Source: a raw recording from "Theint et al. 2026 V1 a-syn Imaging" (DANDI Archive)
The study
Lewy body dementias involve alpha-synuclein aggregates in cortical neurons and impaired visual perception. Thy1-jRGECO1a mice were injected in primary visual cortex (V1) with alpha-synuclein pre-formed fibrils, which seed aggregates, or a control solution, then imaged awake through a cranial window over the following months.

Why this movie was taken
It is one of many recordings collected to compare spontaneous and visually evoked activity. The awake, head-fixed mouse faces a black screen, 3 months after injection; the file does not say which injection it got. Upper layers of V1 are imaged. jRGECO1a, a red calcium indicator, brightens in neurons and their processes when they fire; it does not report aggregates. Left: fluorescence, fixed contrast. Right: same field, dF/F above each pixel's 30th percentile in this clip, black 0% to white +78%, smoothed; faint flickering grain is photon noise. Pixels 1.1 µm. Raw imaging was 10 Hz; four raw frames are averaged per frame (0.4 s), so faster events are blurred. The clip is a 0-59.6 s excerpt (raw frames 2284-2883 of 3000), rigidly aligned; motion in depth and bleaching are uncorrected. It was not chosen for its content and may be uneventful.

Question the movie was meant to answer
Which V1 neurons are active without a visual stimulus, how often, and are they active together or separately?

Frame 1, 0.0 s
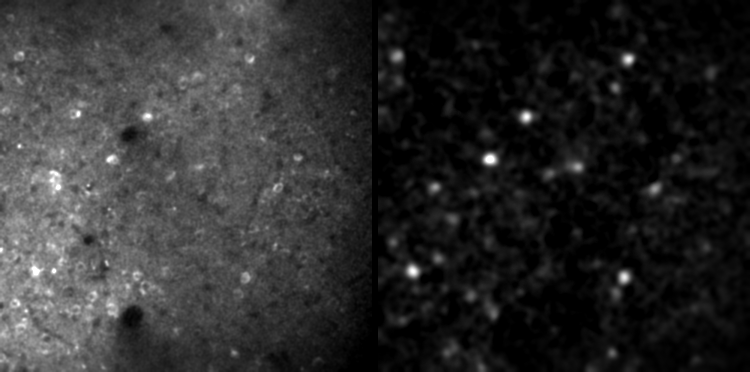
These are upper-layer neurons of V1, mostly pyramidal cells given the Thy1 promoter, embedded in a dense neuropil of dendrites and axons. Many somata appear as rings because jRGECO1a fills the cytoplasm but is largely kept out of the nucleus; the large dark round gaps are probably blood vessels, which carry no indicator. When a pyramidal cell spikes, voltage-gated channels admit calcium and the indicator binds it and brightens. In V1 of published Thy1-jRGECO1a lines the signal then falls by half in only about 110–180 ms (PMC6181368), so a cell that stays bright for a second is probably still firing. With only a black screen to see, spiking here should come from recurrent cortical input, residual thalamic drive and arousal or movement. The recording asks how often each cell fires and whether cells fire together, a balance that synuclein aggregates could disturb.

At this moment a sparse subset is active: about half a dozen somata stand strongly above their own baselines, with several weaker ones, while most visible cells stay near rest. The active cells are scattered among silent neighbours rather than clustered, and the neuropil shows no broad rise, which argues against a field-wide surge. Their overlap within 0.4 s may be coordinated firing or coincidence, and some signals may be the tails of earlier spikes; one frame cannot separate these.

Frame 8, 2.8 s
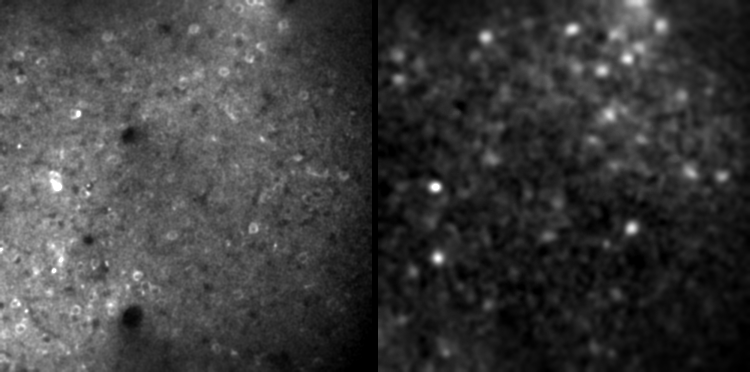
Activity in this patch of V1 falls to a lull and then returns as a partly shared, regional event. Most of the cells active at the start fade sharply by 0.4 s, as expected when calcium is cleared after brief firing, and by 0.8 s both somata and neuropil are near their lowest. Individual cells then re-engage at different times. One neuron toward the upper right drops to about a third at 0.4 s, is very bright again by 1.2 s and stays strong through 2.8 s, so it probably keeps firing rather than giving one burst. Of two adjacent cells lower down, one peaks around 2.0 s and its neighbour around 2.4 s.

By 2.8 s about two dozen somata are up, most of them newly, and many in the upper right along with the neuropil between them. Neuropil pools calcium from many axons and dendrites, so this suggests shared input, perhaps from recurrent cortex or an arousal change. A small shift in depth could also bring new somata into focus, but it would not readily brighten the neuropil too. Scattered cells elsewhere join in, while many remain quiet.

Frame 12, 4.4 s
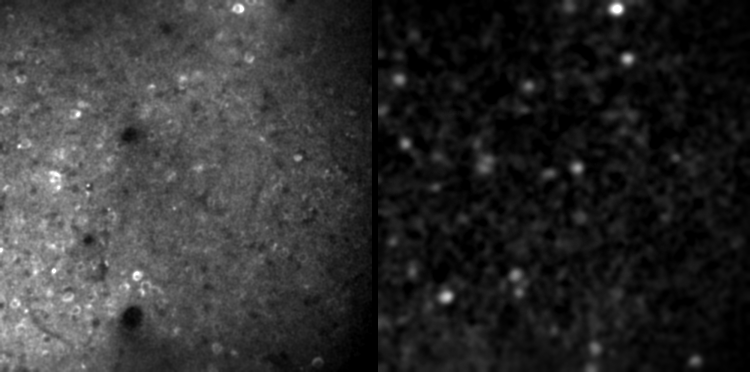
The shared event at 2.8 s is brief, and V1 returns to sparse firing in which cells take turns. By 3.2 s the upper-right neuropil and most of the somata that rose with it have dropped sharply, as have two strongly active cells on the left. A short volley followed by calcium clearance would do this. Such an abrupt joint fall also fits a brief shift in depth, so that alternative remains open.

Two neighbouring upper-right neurons outlast the event and separate in time. One strengthens to a peak at 3.2 s and is weak by 3.6 s. The other dims at 3.2 s, rebounds strongly at 3.6 s, then decays through 4.4 s, which suggests a second burst. At 4.0 s a soma at the top edge and one just above the large lower vessel light up; the first stays bright while the second fades. By 4.4 s about ten scattered cells are up over quiet neuropil, so their firing probably needs no strong local surge.

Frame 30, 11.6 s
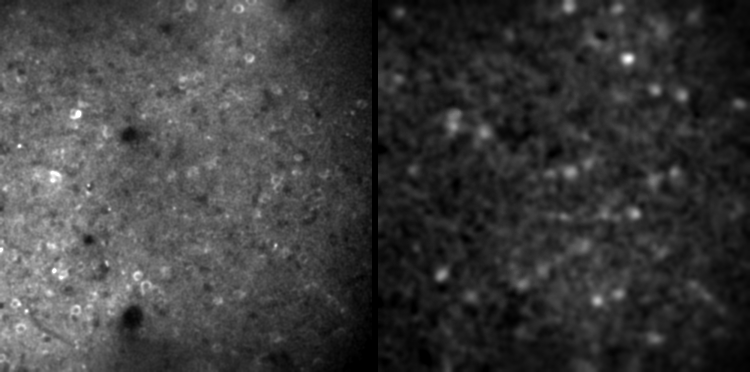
V1 passes from sparse firing through a deep, field-wide lull into two separate collective surges. At 4.8 s several scattered cells are strong. After a mild neuropil rise in the upper half at 5.6 s, only a few somata are strong at 6.8 s. From 8.0 to 8.8 s neurons and neuropil go silent together, with field fluorescence almost a fifth below its clip average at 8.8 s, probably because shared excitatory drive or arousal fell. One neuron left of the upper vessel, bright at 6.8 s, is strong again at 9.2 and 9.6 s while most neighbours stay quiet, so a cell can fire without a local surge.

At 10.4 s neuropil rises across most of the field and many scattered somata are up. By 10.8 s nearly all of it has gone, and at 11.6 s a second surge is just as strong. The small constant puncta do not dim with the collapse, so it probably reflects a real pause in shared input. One upper-right neuron fires strongly in both surges but dips between them, while other members change. Thin, beaded processes at 11.6 s, one leading to a bright soma, are probably active dendrites or axons, although a depth shift could help reveal them.

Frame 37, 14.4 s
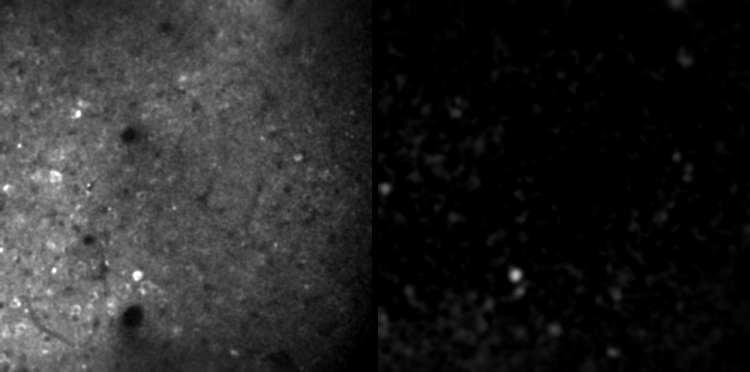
V1's collective state flares twice more and then breaks up, and by 14.4 s the patch drops into another deep lull, with one neuron still strongly active. The neuropil dims at 12.0 s, rises broadly at 12.4 s, weakens and rebounds at 13.2 s before declining, so the shared drive probably fluctuates rather than staying on. A central neuron starts rising at 12.0 s as neuropil dips, peaks with it at 12.4 s and is near baseline by 13.2 s, a brief burst followed by calcium clearance.

Above the large lower vessel, two touching neurons take turns: one is strong at 12.0 s, its neighbour from 12.8 s. That neighbour stays bright through 14.4 s, too long for a single short burst, so it probably keeps firing even as the field goes quiet. A left-edge neuron, strong at 13.6 and 14.0 s, is nearly down by 14.4 s.

The neuropil's final collapse within 0.4 s probably reflects withdrawn shared input, since the tissue structure in view barely changes during it.

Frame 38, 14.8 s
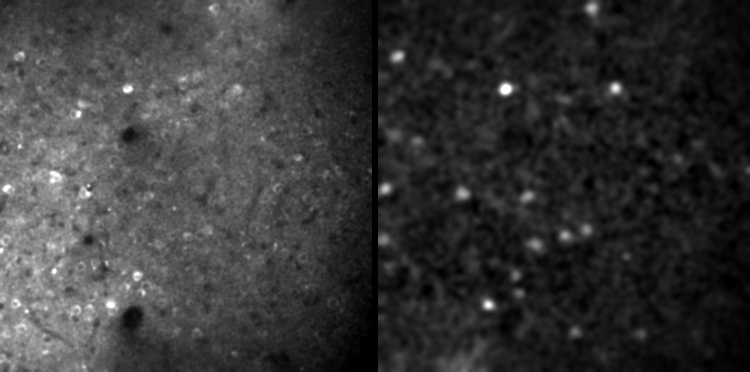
V1 leaves the lull within 0.4 s as a scattered set of neurons switches on together. About a dozen somata are now clearly up, the strongest just above the upper vessel, with others near the top edge, across the middle and left of the large lower vessel. Most were near baseline at 14.4 s, so their near-simultaneous onset suggests a shared excitatory input that drives only selected cells to spike. The neuropil lifts across the whole field at the same moment, with mean fluorescence up by about 15%, a broader rise than the regional one at 2.8 s.

The long-active neuron above the lower vessel has dropped to a weak signal just as the others rise, so its sustained firing has probably stopped. The left-edge neuron, nearly down at 14.4 s, is strong again.

Several ring-shaped somata also become clearer while a thin dark vessel at lower left fades, which fits a depth shift. Because this structural change comes with the rebound and not with the collapse before it, it may have brought some of these somata into view, but it is a poor explanation for the preceding lull.

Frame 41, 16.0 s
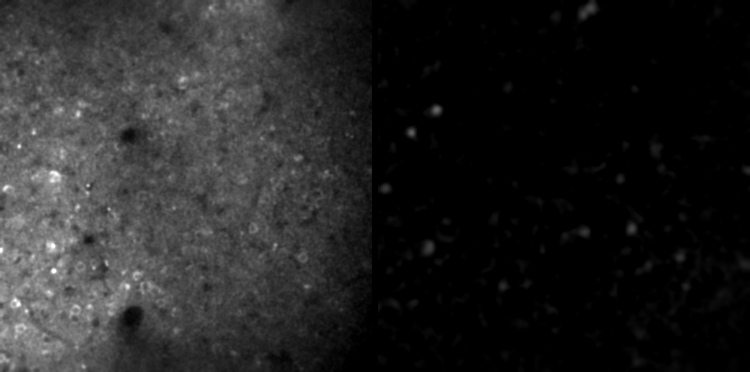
V1's volley is short-lived, and the patch slides into another lull by 16.0 s, with only a few weakly active somata over nearly dark neuropil. The neuron above the upper vessel falls sharply by 15.2 s, stays dimly visible at 15.6 s and is almost gone at 16.0 s, as expected if a brief burst ended and calcium was then cleared. The neuron left of the large lower vessel falls faster, losing about three quarters of its signal within 0.4 s. That is still within reach of clearance alone, given half-decay times of 110–180 ms in Thy1-jRGECO1a lines (PMC6181368), so it probably just stopped firing earlier.

The volley was not perfectly synchronous. One of two adjacent central neurons strengthens to a peak at 15.2 s while most others fade, then weakens, which suggests later spiking. At 16.0 s two neurons on the upper left are modestly up despite the silence around them. The neuropil's decline over several frames, with little change in the structures in view, fits waning shared input better than a jolt of the tissue.

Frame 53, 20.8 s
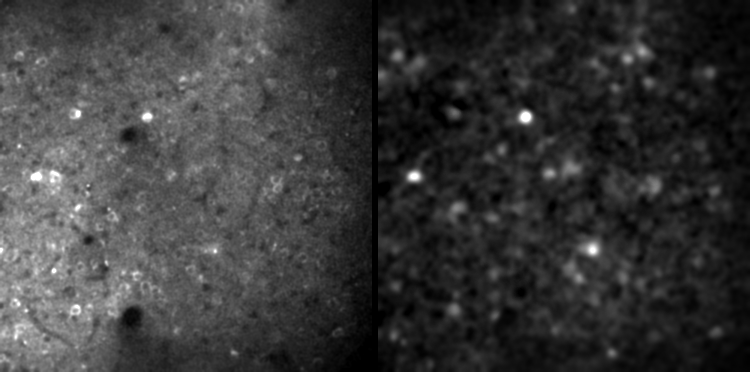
V1 sinks to near silence, passes through a weak wave of activity, falls back, then re-enters a broad, collective state. The lull is deepest at 17.2 s, yet the neuron left of the upper vessel is strongly active then, almost alone in the field. By 17.6 s neuropil rises faintly, with one neuron near the top strongly active. At 18.4 s that neuron is weaker, while the neuron left of the upper vessel fires again as the strongest and a few cells above the large lower vessel join. Shared input therefore probably raises excitability without fixing which cells spike or when.

Most of this has decayed by 20.0 s. Within 0.8 s neuropil then lifts field-wide and three widely separated sources become strong. One lies beside the upper vessel, close to but distinct from the cell above that vessel that led the 14.8 s volley; it was weakly up at 19.2 s, so it is re-recruited within this interval. Ring-shaped somata in the upper left sharpen at 20.4 s, so a depth shift may have changed which cells are visible. The neuropil keeps rising to 20.8 s with the view steady, so that part more likely reflects spiking.

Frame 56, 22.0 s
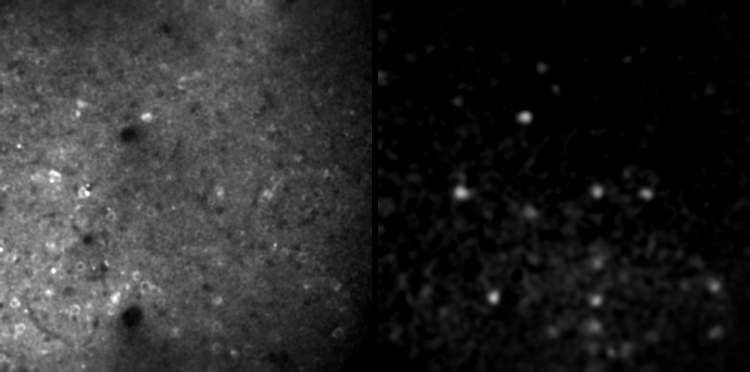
V1's collective state ebbs over more than a second, and a different set of neurons takes over as the neuropil quiets. By 21.2 s the neuropil has dimmed by about a third; it holds at 21.6 s and collapses only at 22.0 s. The lower central source weakens at 21.2 s and is nearly gone at 21.6 s. The left-hand neuron weakens at 21.2 s and has faded by 21.6 s. The neuron beside the upper vessel stays strong through 21.6 s and is fading at 22.0 s, so it probably kept firing for about a second before clearance dominated.

At 21.6 s three neurons across the middle and several lower ones are up, most holding to 22.0 s; the one just above-left of the large lower vessel had begun at 21.2 s. They outlast the neuropil, which suggests selective local input rather than a general surge. The tissue structure in view stays nearly constant here, so this turnover is more likely a real change in which cells fire than a swap of focal plane. By 22.0 s the upper neuropil is almost dark while the lower half retains a faint signal, probably reflecting regionally uneven input.

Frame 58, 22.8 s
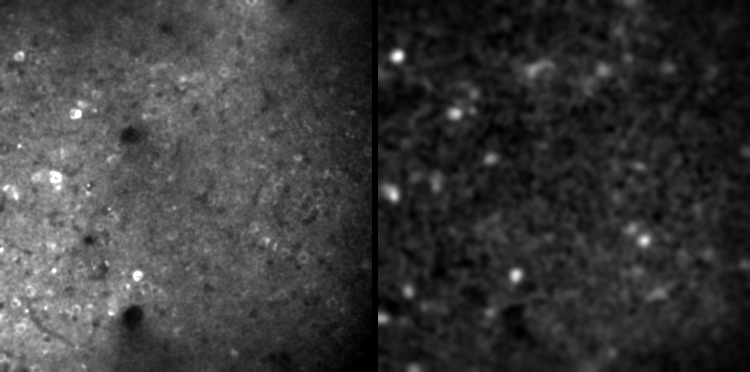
V1 drops through another brief lull and rebounds by 22.8 s into a field-wide active state with a largely new set of neurons. By 22.4 s the neuron beside the upper vessel is undetectable and the others have faded sharply, with the left-hand cell lasting longest. The lower half still holds the faint neuropil signal noted at 22.0 s.

The neuron just above the large lower vessel starts to brighten during this lull and is strong at 22.8 s, so it probably began spiking before the shared rise. Neuropil then lifts everywhere within 0.4 s, and cells in the upper left, at the left edge and right of centre become strong. The neuron left of the upper vessel is re-recruited, which fits shared excitation engaging different subsets each time.

However, the left-hand soma's ring disappears as other rings sharpen, so depth movement probably explains part of this turnover.

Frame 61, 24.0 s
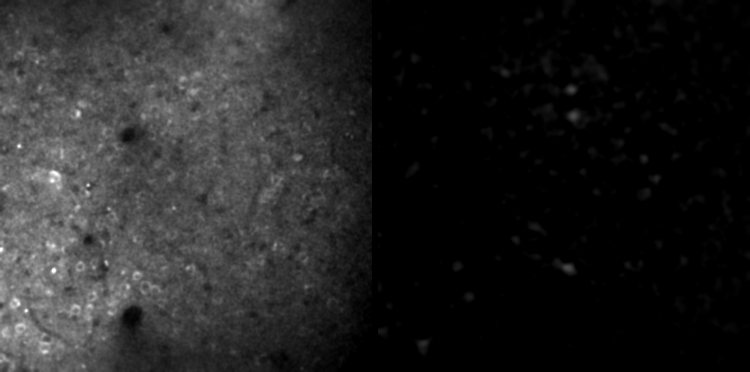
V1's collective state unwinds over about a second into another near-total lull, with neurons taking turns as it fades. Neuropil stays raised at 23.2 s, most in the upper middle, dims at 23.6 s with the lower half darkening first, and is almost silent at 24.0 s. This reverses the 22.0 s pattern, so neither half is consistently the last to quiet.

Right of centre, the strong neuron at 22.8 s gives way to its neighbour at 23.2 s. A third cell farther up, already rising then, peaks at 23.6 s with two weaker neighbours. This could be sequential spiking, but a moving focal plane could imitate it: the third cell's ring is crisp at 23.6 s and only a blurred patch at 24.0 s.

The neuron above the large lower vessel is strong through 23.2 s, then drops sharply, yet a dim ring remains there. That favours the end of firing and calcium clearance over loss of focus. The final field-wide collapse comes with no broad change in the structures in view, so it probably reflects falling activity.

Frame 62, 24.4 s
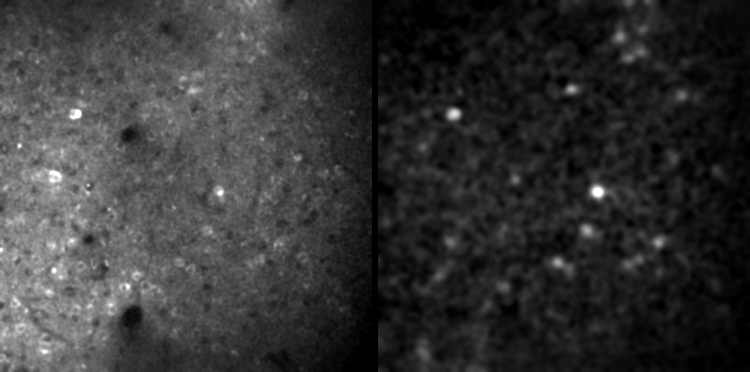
V1 rebounds from near silence within 0.4 s, again recruiting a sparse, scattered set of neurons over a field-wide rise in neuropil that lifts mean fluorescence by about 16%. The strongest response comes from a neuron just right of centre that was indistinguishable from background at 24.0 s, so it probably fired a burst of spikes within this interval. The neuron left of the upper vessel is strongly active too; having joined at 9.2, 17.2, 18.4 and 22.8 s, it now looks like a frequent participant, even though much of the active set changes between events. Weaker cells join below the central neuron and near the top edge, which suggests a shared input that drives only a few cells hard.

Of two adjacent neurons below centre, the one weakly active at 24.0 s dims as its left neighbour rises. This could be turn-taking, but the neighbour's ring also becomes clearer while several lower-left rings fade. A depth shift may therefore contribute to this swap; it is less likely to explain the strong signals or the neuropil lift.

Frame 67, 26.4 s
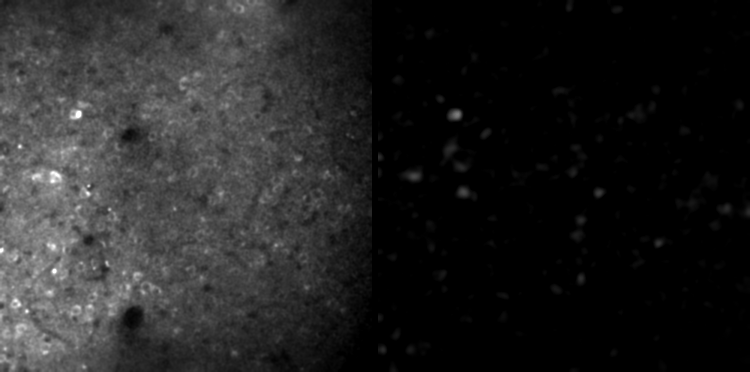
V1 keeps firing for about a second as a relay of single neurons, then sinks into another deep lull by 26.4 s. The neurons just right of centre and left of the upper vessel stay strong at 24.8 s, when the neuron above the large lower vessel joins abruptly even as neuropil dims. At 25.2 s that neuron is weakening and another left of the same vessel peaks as the neuropil surges again across the field; at 25.6 s a cell below centre takes over while it ebbs. These staggered onsets spread across rising and falling neuropil favour separate bursts within a fluctuating shared drive over one volley.

The neuron left of the upper vessel holds through 25.2 s, so it probably fired repeatedly before calcium clearance dominated, and it is modestly up again at 26.4 s over silent neuropil. The right-of-centre neuron has almost gone by 25.2 s, leaving a thin streak where its soma was, and faintly reappears as a ring at 26.0 s. It may briefly have left focus as well as stopped firing. The neuropil's decline into the lull spans several frames and more probably reflects waning excitatory drive.

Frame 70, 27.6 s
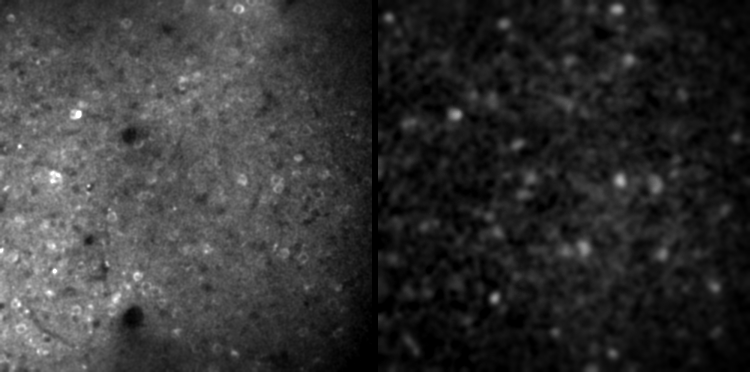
V1 climbs out of its lull more gradually this time, with activity appearing first in the upper right and becoming field-wide by 27.6 s. At 26.8 s most of the patch is silent, but upper-right neuropil lifts faintly and two adjacent neurons above the large lower vessel begin to brighten. By 27.2 s neuropil is up across the upper and right parts, and several upper-right somata have joined. This staged recruitment suggests excitation spreading through cortex, and the structures in view stay nearly constant through it, which makes a tilted plane moving in depth a less likely explanation.

The neuron left of the upper vessel weakens at 26.8 s, then peaks at 27.2 s, another re-recruitment. One of the lower pair peaks with it but is near baseline at 27.6 s with its ring still visible, as expected if a brief burst ended and calcium was cleared.

By 27.6 s central and right-hand neurons have largely replaced the earlier set as neuropil rises further, so the shared drive probably outlasts the cells that fired first.

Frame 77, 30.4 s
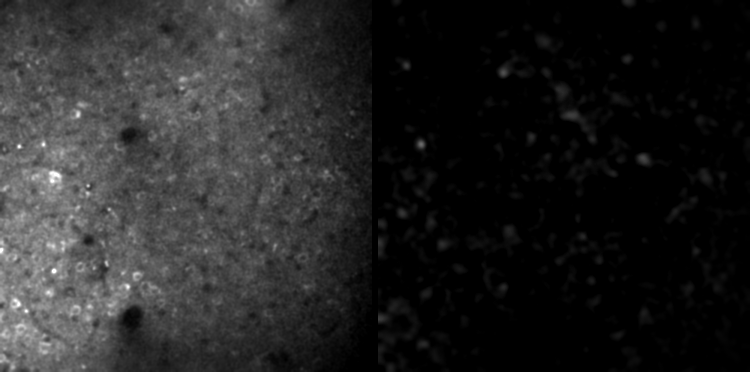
V1 alternates between near-silence and short recoveries, first carried by a few strongly active neurons and later by a regional rise. At 28.0 s the neuropil falls steeply and only a few central and right-hand cells remain up. The neuron left of the upper vessel falls to baseline, then is very bright at 28.4 and 28.8 s, probably from renewed bursting. Its outline remains in view at 28.0 s, so this was probably a real pause: jRGECO1a in Thy1 lines decays by half in 110–180 ms (PMC6181368), fast enough for such a gap. The neuron above the large lower vessel joins at 28.4 s and stays strong through 28.8 s over moderate neuropil.

By 29.6 s both have dropped, while a neighbour just left of the first is now up and persists to 30.0 s. An upper-right neuron, faint at 29.6 s, strengthens at 30.0 s as neuropil around it lifts most, suggesting regional shared input. By 30.4 s nearly everything is dim. A faint oblique streak in the upper middle may be a dendrite, but changed rings suggest the focal plane moved too.

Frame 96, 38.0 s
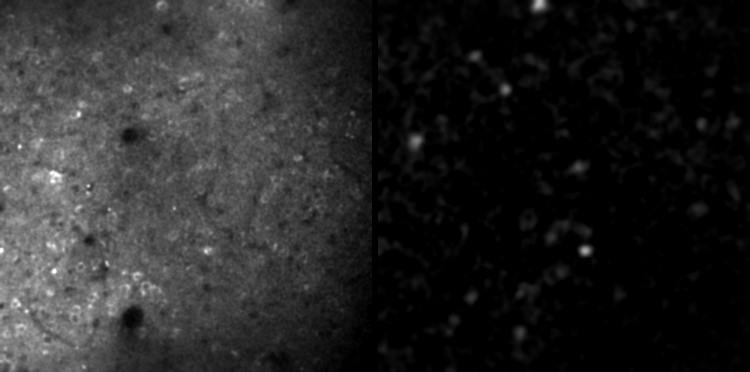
V1 passes through one brief collective rise, then returns to sparse activity dominated by a single frequent neuron, and by 38.0 s by a different scattered set. At 31.6 s neuropil lifts across the whole field, yet only one neuron, below centre, responds very strongly. By 32.0 s, as the neuropil fades, more cells join: a right-hand neuron is the brightest and the neuron left of the upper vessel is strong. By 33.2 s neurons and neuropil are almost silent again.

The neuron left of the upper vessel then dominates: it fires again by 34.0 s, is weaker at 34.4 s, brightest at 35.6 s and still up at 36.8 s. Given clearance well within a second, this means repeated bursting, mostly over weak neuropil. The neuron above the large lower vessel is modestly active on and off from 31.6 to 34.4 s, then quiets while the other peaks, so these two frequent participants are not locked together.

By 38.0 s both are down, and cells at the top edge, on the left and below centre are up. One ring in the upper left newly sharpens, so a depth shift may contribute to the turnover.

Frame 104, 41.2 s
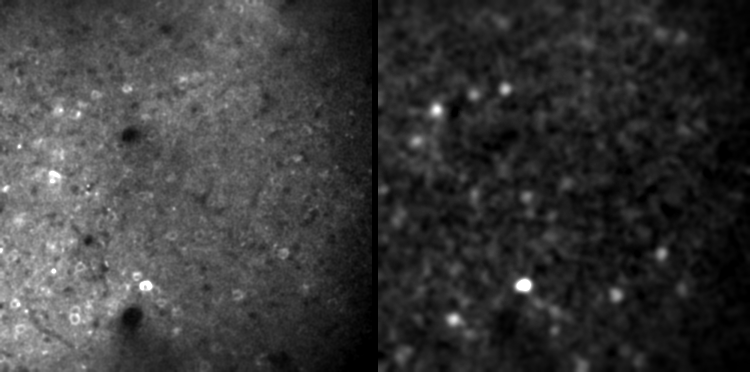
V1 falls almost silent by 39.2 s, then recovers in stages to a field-wide active state at 41.2 s. The top-edge neuron peaks at 38.4 s and fades, the below-centre neuron peaks later, at 38.8 s, and the left-hand one dims earlier, so they do not share one time course.

Above the large lower vessel, the touching pair takes turns again: the right-hand cell is strong at 39.6 s, its neighbour at 40.0 s, and the right-hand cell is weakly up at 40.8 s before becoming the brightest in the field at 41.2 s. Its ring stays visible between peaks, favouring separate bursts over loss of focus, and its final jump probably reflects many spikes in quick succession.

At 40.4 s several scattered cells, led by the neuron above the upper vessel, rise over mild neuropil, and that neuron stays strong at 40.8 s when the rest quiets. Neuropil then lifts everywhere within 0.4 s, and it is the left-hand neighbour of the neuron left of the upper vessel that joins strongly, not that frequent participant itself. The rings that change do so mainly before this step, so the rise probably reflects shared excitation.

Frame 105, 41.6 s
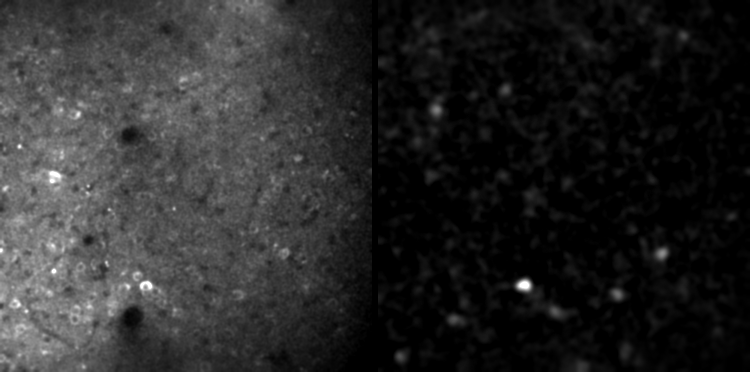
V1's collective state collapses within 0.4 s, while a few neurons outlast it. The neuropil that had lifted everywhere at 41.2 s is nearly dark, so the shared input was probably brief. The right-hand cell of the touching pair above the large lower vessel remains the brightest in the field, only slightly down, which fits continued spiking after its large burst. Of two lower-right neurons, one holds almost steady and the other loses about a third of its signal, while a cell right of the large lower vessel weakens modestly, so somatic firing again does not simply follow the neuropil.

The upper-left group falls most: the left-hand neighbour of the neuron left of the upper vessel and the cell above that vessel drop to less than half, and the cell between them is almost gone. Calcium clearance after firing stops can account for falls of this size within 0.4 s. Some of these rings look fainter as they dim, but the structures in view change little overall, so the uneven loss probably reflects which cells stopped firing and which went on.

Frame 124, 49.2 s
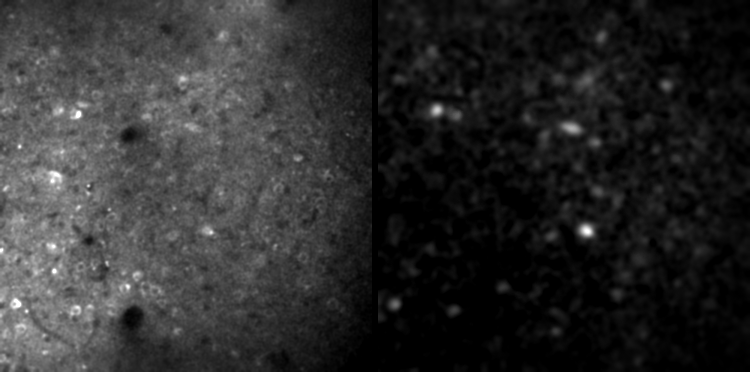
V1 has one more field-wide surge at 42.0 s, then continues as a relay of changing small groups, with shared input that seems to shift across the patch. The surge follows the collapse by only 0.4 s but recruits few strong cells. By 42.8 s the right-hand cell of the touching pair is near baseline but its ring remains, so its large burst probably ended and calcium was cleared. A left-side neuron is strong then, but gone by 44.0 s.

Neuropil is faintly up in the lower half at 44.0 s and mostly lower left at 45.6 s, field-wide at 46.8 s, low at 48.0 s, then up mainly in the upper and right parts at 49.2 s. This could be regionally uneven excitation or a tilted focal plane moving in depth.

The neuron left of the upper vessel is strong from 44.4 to 45.6 s and again at 46.8 s; by 49.2 s it is only weakly up while its left-hand neighbour is stronger, so even adjacent cells need not fire together. A top-edge neuron is very bright at 46.8 and 47.2 s, and a central neuron dominates at 49.2 s. Both probably burst, although depth movement may contribute to the turnover.

